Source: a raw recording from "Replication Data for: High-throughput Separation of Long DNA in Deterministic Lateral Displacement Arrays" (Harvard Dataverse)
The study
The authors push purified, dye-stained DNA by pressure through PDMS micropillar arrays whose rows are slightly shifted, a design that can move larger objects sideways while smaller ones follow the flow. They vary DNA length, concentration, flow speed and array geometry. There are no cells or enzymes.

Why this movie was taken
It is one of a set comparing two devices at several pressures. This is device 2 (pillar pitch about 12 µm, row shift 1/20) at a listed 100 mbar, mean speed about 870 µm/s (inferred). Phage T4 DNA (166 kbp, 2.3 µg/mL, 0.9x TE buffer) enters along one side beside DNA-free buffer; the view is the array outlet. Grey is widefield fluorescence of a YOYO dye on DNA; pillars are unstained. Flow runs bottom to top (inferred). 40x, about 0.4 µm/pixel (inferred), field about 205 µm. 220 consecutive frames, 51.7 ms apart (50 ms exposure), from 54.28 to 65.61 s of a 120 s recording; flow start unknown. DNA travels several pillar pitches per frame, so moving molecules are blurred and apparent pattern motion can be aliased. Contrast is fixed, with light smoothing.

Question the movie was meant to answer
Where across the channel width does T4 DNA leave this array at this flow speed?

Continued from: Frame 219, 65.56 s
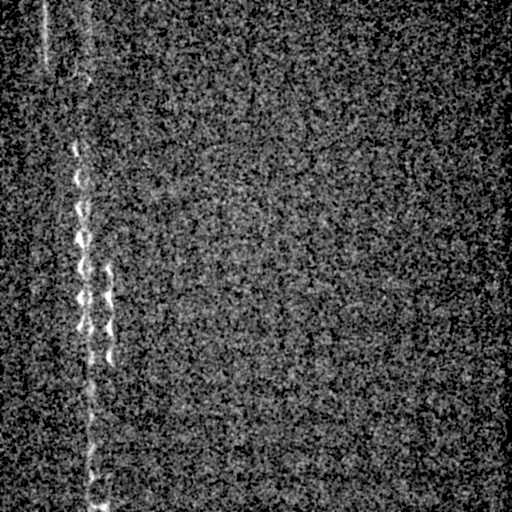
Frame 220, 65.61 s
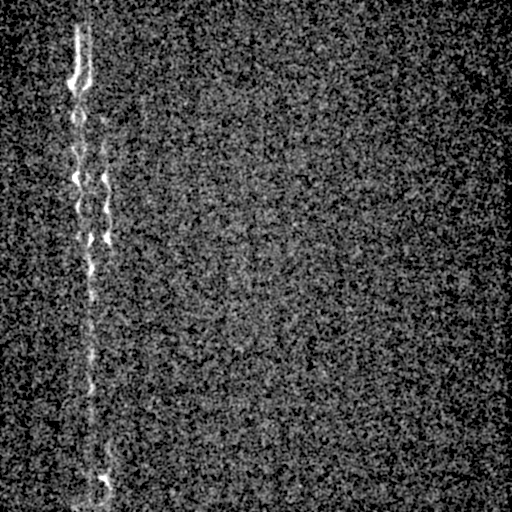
The T4 DNA in the 32 µm lane now leaves the array through two lines, near 31 and 36 µm. Its front advances about 47 µm (900 µm/s), and its new streak still overlaps the old one by roughly 27 µm, again supporting extended DNA or several molecules in file. Both exit lines reach equally far downstream, with the left brighter. They come from strands at the two edges of one pillar gap, which fan apart as the gap opens into an outlet slot: one hugs the slot's side wall, the other runs down its middle. One long molecule spread across the gap, or two molecules side by side, would look the same.

The 43 µm signal remains compatible with a compact coil: its new rear abuts the old front, at roughly 700-900 µm/s, although faint DNA now runs ahead. It drifts only about 1 µm left, with its pillar column. Upstream, bright DNA has moved from the bridged row to a cup one row downstream, suggesting slow slip or a new arrival.

The 18 µm exit has emptied. Over these 11 s, T4 leaves in pulses within about 18-36 µm, mostly near 36 µm, in the two outlet slots nearest the left wall. The paths in this field alone do not show whether bumping brought it there.

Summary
Pressure-driven flow carries dye-stained T4 genomes around pillars. A bumped object would follow the row shift sideways, whereas an object in zigzag mode stays with the flow. From 54.28 s, DNA left mainly in one lane about 36 µm from the left edge, in pulses over a faint steady trickle, with weaker intervals (56.82, 59.09 s). Side exits opened near 18 µm (55.94, 57.69, 60.23, 62.25, 63.64 s) and 31 µm (54.80, 55.94, 58.16, 61.37, 64.42, 65.45 s). The 31 and 36 µm lines share one outlet slot; 18 µm lies in the next slot, beyond a dividing wall.

DNA in mid-gap moved at roughly 1.2 mm/s or slightly more. DNA hugging pillar flanks crept at about 0.24 mm/s in the most upstream rows in view, then sped up to 0.5–0.9 mm/s. Some streaks fit compact coils smeared by the exposure; others overlapped between frames, implying extended DNA or several molecules in file (57.28, 65.61 s). DNA also curled around pillars, including an apparent hairpin at 60.75 s, but these contacts cleared. Many row-spaced spots were moving DNA (57.85–58.01, 63.64–63.70, 64.27–64.42 s), so some apparent holding was only slowing.

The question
The movie answers this for the width in view, which includes both side walls, about 190 µm apart. T4 leaves in a band about 18–36 µm from the left edge of the field, through the two outlet slots nearest the left wall. Roughly three quarters of the exit signal runs near 36 µm, with the rest near 31 and 18 µm. No clear DNA leaves across the remaining roughly 165 µm.

Whether bumping brought it there cannot be read from the paths. The leftward lean over the last rows (65.14 s) matches an outward splay of the pillar columns themselves, mirrored near the opposite wall, and the outlet walls then steer each stream. DNA keeps beside its own columns, but only about 14 rows are visible, fewer than the 20 in which a zigzagging molecule would cross one. The side where sample enters is also out of view. Companion recordings of this device show that position depends on flow: at 1.7 mbar DNA exits mostly 100–176 µm across, at 10 mbar about 31–85 µm, and at 200 mbar about 13–36 µm. If the inlet stream was the same, T4 cannot simply follow the flow at every speed; whether displacement acts at high or low speed needs the inlet position. Eleven seconds also sample few molecules.

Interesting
1. DNA repeatedly cups pillars and then clears (60.28–61.47, 62.97–63.59 s), only in the few most upstream rows in view. Three times a cup near 28 µm was followed by a streak in the left lane and an exit near 18 µm (58.21–58.42, 60.75–60.95, 62.04–62.25 s). Flow probably drapes genomes over pillars until the longer arm pulls the molecule free, so the pillar side on which it slips off may choose its exit. I am moderately sure of brief contact, less sure of true hooking. Sub-millisecond exposures or stroboscopic light at low DNA concentration would show single molecules unhooking.

2. Beaded files of 135–160 µm (57.44, 62.56 s) exceed one genome's contour even after subtracting blur. Several molecules probably travel together, perhaps released from upstream snags; chance arrivals or entangled DNA could also explain it. Confidence is moderate for several molecules, low for the cause. Two-colour DNA mixtures, and arrival-time statistics at several dilutions, would test this.

3. Compact-looking and extended DNA pass side by side (65.56–65.61 s). Conformation may depend on each molecule's recent pillar contacts, and could change its effective size and lane. Position within a gap also sets speed, and hence streak length, so part of the difference may be the lane itself. Confidence is low, since fragments or multiple molecules would look similar. Tracking length-verified single genomes through many rows would test whether extension predicts sideways motion.

